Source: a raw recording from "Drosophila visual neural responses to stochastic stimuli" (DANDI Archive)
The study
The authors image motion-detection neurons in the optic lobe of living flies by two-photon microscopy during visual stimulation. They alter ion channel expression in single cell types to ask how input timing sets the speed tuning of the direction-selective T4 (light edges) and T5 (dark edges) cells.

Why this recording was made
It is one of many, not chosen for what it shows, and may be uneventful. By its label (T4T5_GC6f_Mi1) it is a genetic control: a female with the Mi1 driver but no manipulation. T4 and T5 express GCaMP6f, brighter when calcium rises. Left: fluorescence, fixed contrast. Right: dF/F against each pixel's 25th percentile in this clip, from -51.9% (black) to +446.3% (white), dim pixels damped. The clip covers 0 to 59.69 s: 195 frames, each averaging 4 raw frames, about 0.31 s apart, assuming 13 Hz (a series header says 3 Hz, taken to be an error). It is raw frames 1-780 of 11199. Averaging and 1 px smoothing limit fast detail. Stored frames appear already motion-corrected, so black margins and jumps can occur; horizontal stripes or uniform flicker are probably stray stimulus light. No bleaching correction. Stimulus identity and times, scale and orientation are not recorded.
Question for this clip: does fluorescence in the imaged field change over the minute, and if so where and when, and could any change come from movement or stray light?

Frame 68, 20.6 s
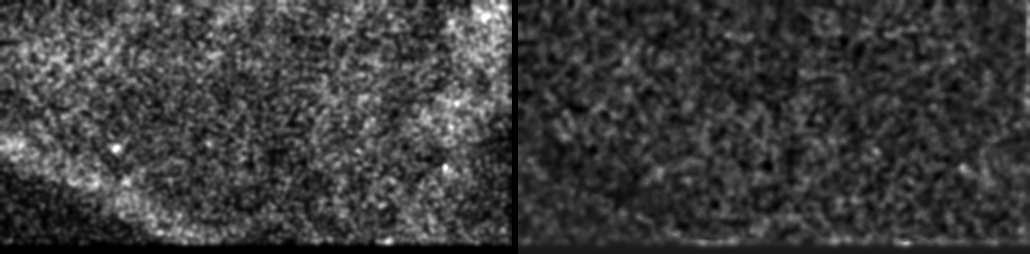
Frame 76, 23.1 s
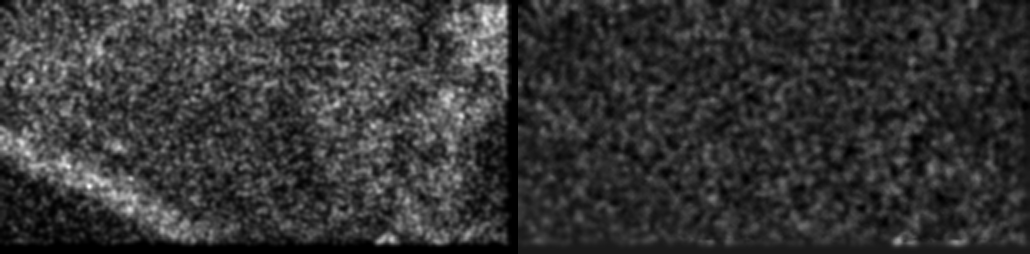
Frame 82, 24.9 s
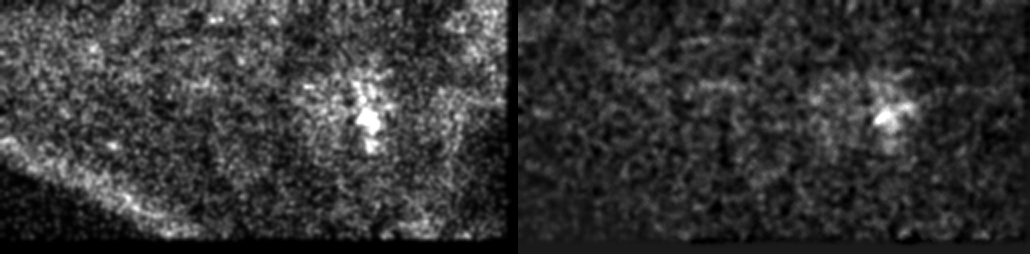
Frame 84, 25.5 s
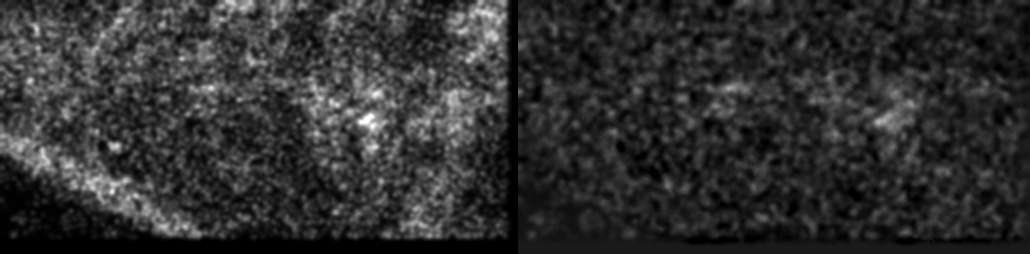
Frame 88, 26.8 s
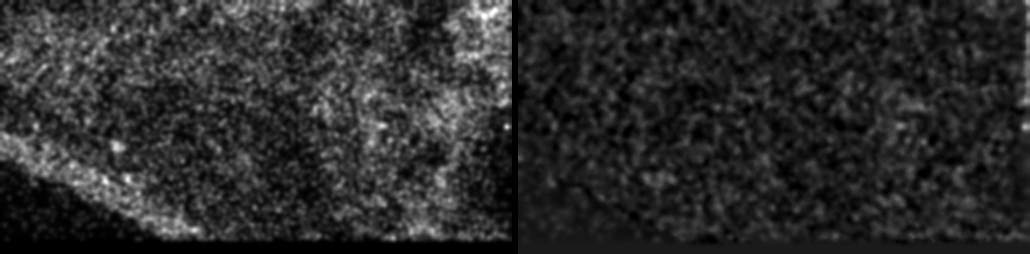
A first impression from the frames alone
Two parallel calcium fronts cross the T4/T5 neurites as stray light falls. In the frames, weak signal starts at two sites at about 23.7 s. Both move away from the lower margin in parallel. The flank-side front peaks at nearly four times rest at 24.9 s and decays in place by 26.8 s, while the compact spot and flank patch do not travel. T5 is known to prefer dark edges, and the lobula plate maps visual space repeatedly across layers. Inference: one dark edge recruits two retinotopic maps at once, such as two lobula plate layers, or lobula plate and lobula. If so, one small field could give two independent readings of the edge's position.

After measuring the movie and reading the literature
Two calcium fronts climb as the screen darkens
While the fly's screen was probably darkening, calcium rose in step at two places in its motion-detecting tissue, as expected of cells that keep an orderly map of the visual world; this was clear in two of six flies.

Several tests that would settle the cause could not be run: no stimulus log, raw-rate frames or anatomical label exists here. What follows separates what is seen from what is inferred.

Seen: in one of this movie's two dark sweeps, weak signal appears at two places near the lower edge at 23.7 s. The right one climbs about 43 px in three frames, reaches 3.4 times rest at 24.9 s and fades in place. The left one is visible low down and then about 40 px higher, but is near noise between. A moving-front filter picks out both well above its comparison frames. The image shifted by at most one pixel in the sweep and stray light was falling. Averaging four frames blurs each step by about 0.3 s and could hide a delay, but cannot create 40 px of travel. My measurements use the fluorescence panel, not the baseline-scaled one, and one fixed minute of a longer recording says nothing about how often this happens. The file had already been motion-corrected, and errors inside that step cannot be checked.

The stray-light schedule is shared by all five other flies. In one of them, with a similar view, a V-shaped front climbs in the first dark sweep and descends in the second, in all seven strips measured and without displacement. That reversal is the best evidence that fronts follow an edge. Four other flies show no dark front, two of them poor tests because of movement, and the main fly shows none in its second dark sweep. So the count is two of six flies and three of twelve sweeps.

Inferred: T4 and T5 cells map visual space in order, so an edge should cross each copy of the map. The right zone prefers dark in both similar views, fitting T5 dendrites in the lobula. In the second fly, light fills the oblique band and fibres leading to the middle site, fitting T4 cells reaching the lobula plate. Other measurements count against this. In the main fly the band was equally bright before any light sweep, silent in the second light sweep, and the middle site's light response came about 3 s too early. The continuous V also allows a single bent front. I put the two-compartment account at 50%.

The claim of two independent readings is unsupported, since the same cells may make both. Known wiring and maps predict matched fronts. The source paper could not be opened. The result is real in this clip, ordinary, and not strongly repeated.

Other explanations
1. Two lobula plate layers (25%). For: paired columns to light in rec_15983222 and rec_15982994, though unequal or weak; known repeated maps. Against: strong dark preference of the right zone in 2 of 2 similar views.
2. One front along bent fibres (20%). For: joining strip raised at f82-84; in rec_15982558 all seven adjacent strips move, forming a continuous V. Against: gap at f78-79.
3. Spontaneous wave (about 7%). For: dark sweep 2 gives nothing in the main movie, and four other flies show no dark front. Against: same seconds in rec_15982558, which reverses in sweep 2. The one-off main event alone cannot exclude it.
4. Movement (<2%): displacement at most 1 px; local 2.4-fold rise.
5. Stray light (<1%): falling and subtracted.

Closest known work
Nearest: PMC8769539 (opened by passages): GCaMP6f in T4/T5 terminals, ON and OFF edges, retinotopic maps in each lobula plate layer. Same cells, indicator and stimulus kind; differs in reporting direction tuning, with no simultaneous fronts in the passages read.
PMC6797552 (opened by passages): electron microscopy; lobula-lobula plate axons run in parallel, T5 goes from Lo1 to one lobula plate layer. Predicts matched fronts; anatomy only.
PMC5582866 (opened by passages): T4 ON, T5 OFF, retinotopic columns; local stimuli.
PMC5047565 (opened by passages): topographic T4/T5 terminal responses to gratings.
Left as new: only the raw picture of both sites advancing within one edge sweep; no new principle.

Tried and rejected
Movement and stray light were rejected for the main event. Whole-field fits of peak time in the main movie were noisy (r 0.37) and not used. A reversed front in the main movie's dark sweep 2 was sought and not found (z 1.9, 2.2); the filter does find sweep 1. Light-sweep front speeds in rec_15982558 were dropped because f41 and f112-113 jump sideways. My first draft counted 3 of 5 movies as repeats and called the oblique band light-only in both flies; a check supports neither. Dropping frames by image similarity also drops active frames, so it understates real responses.

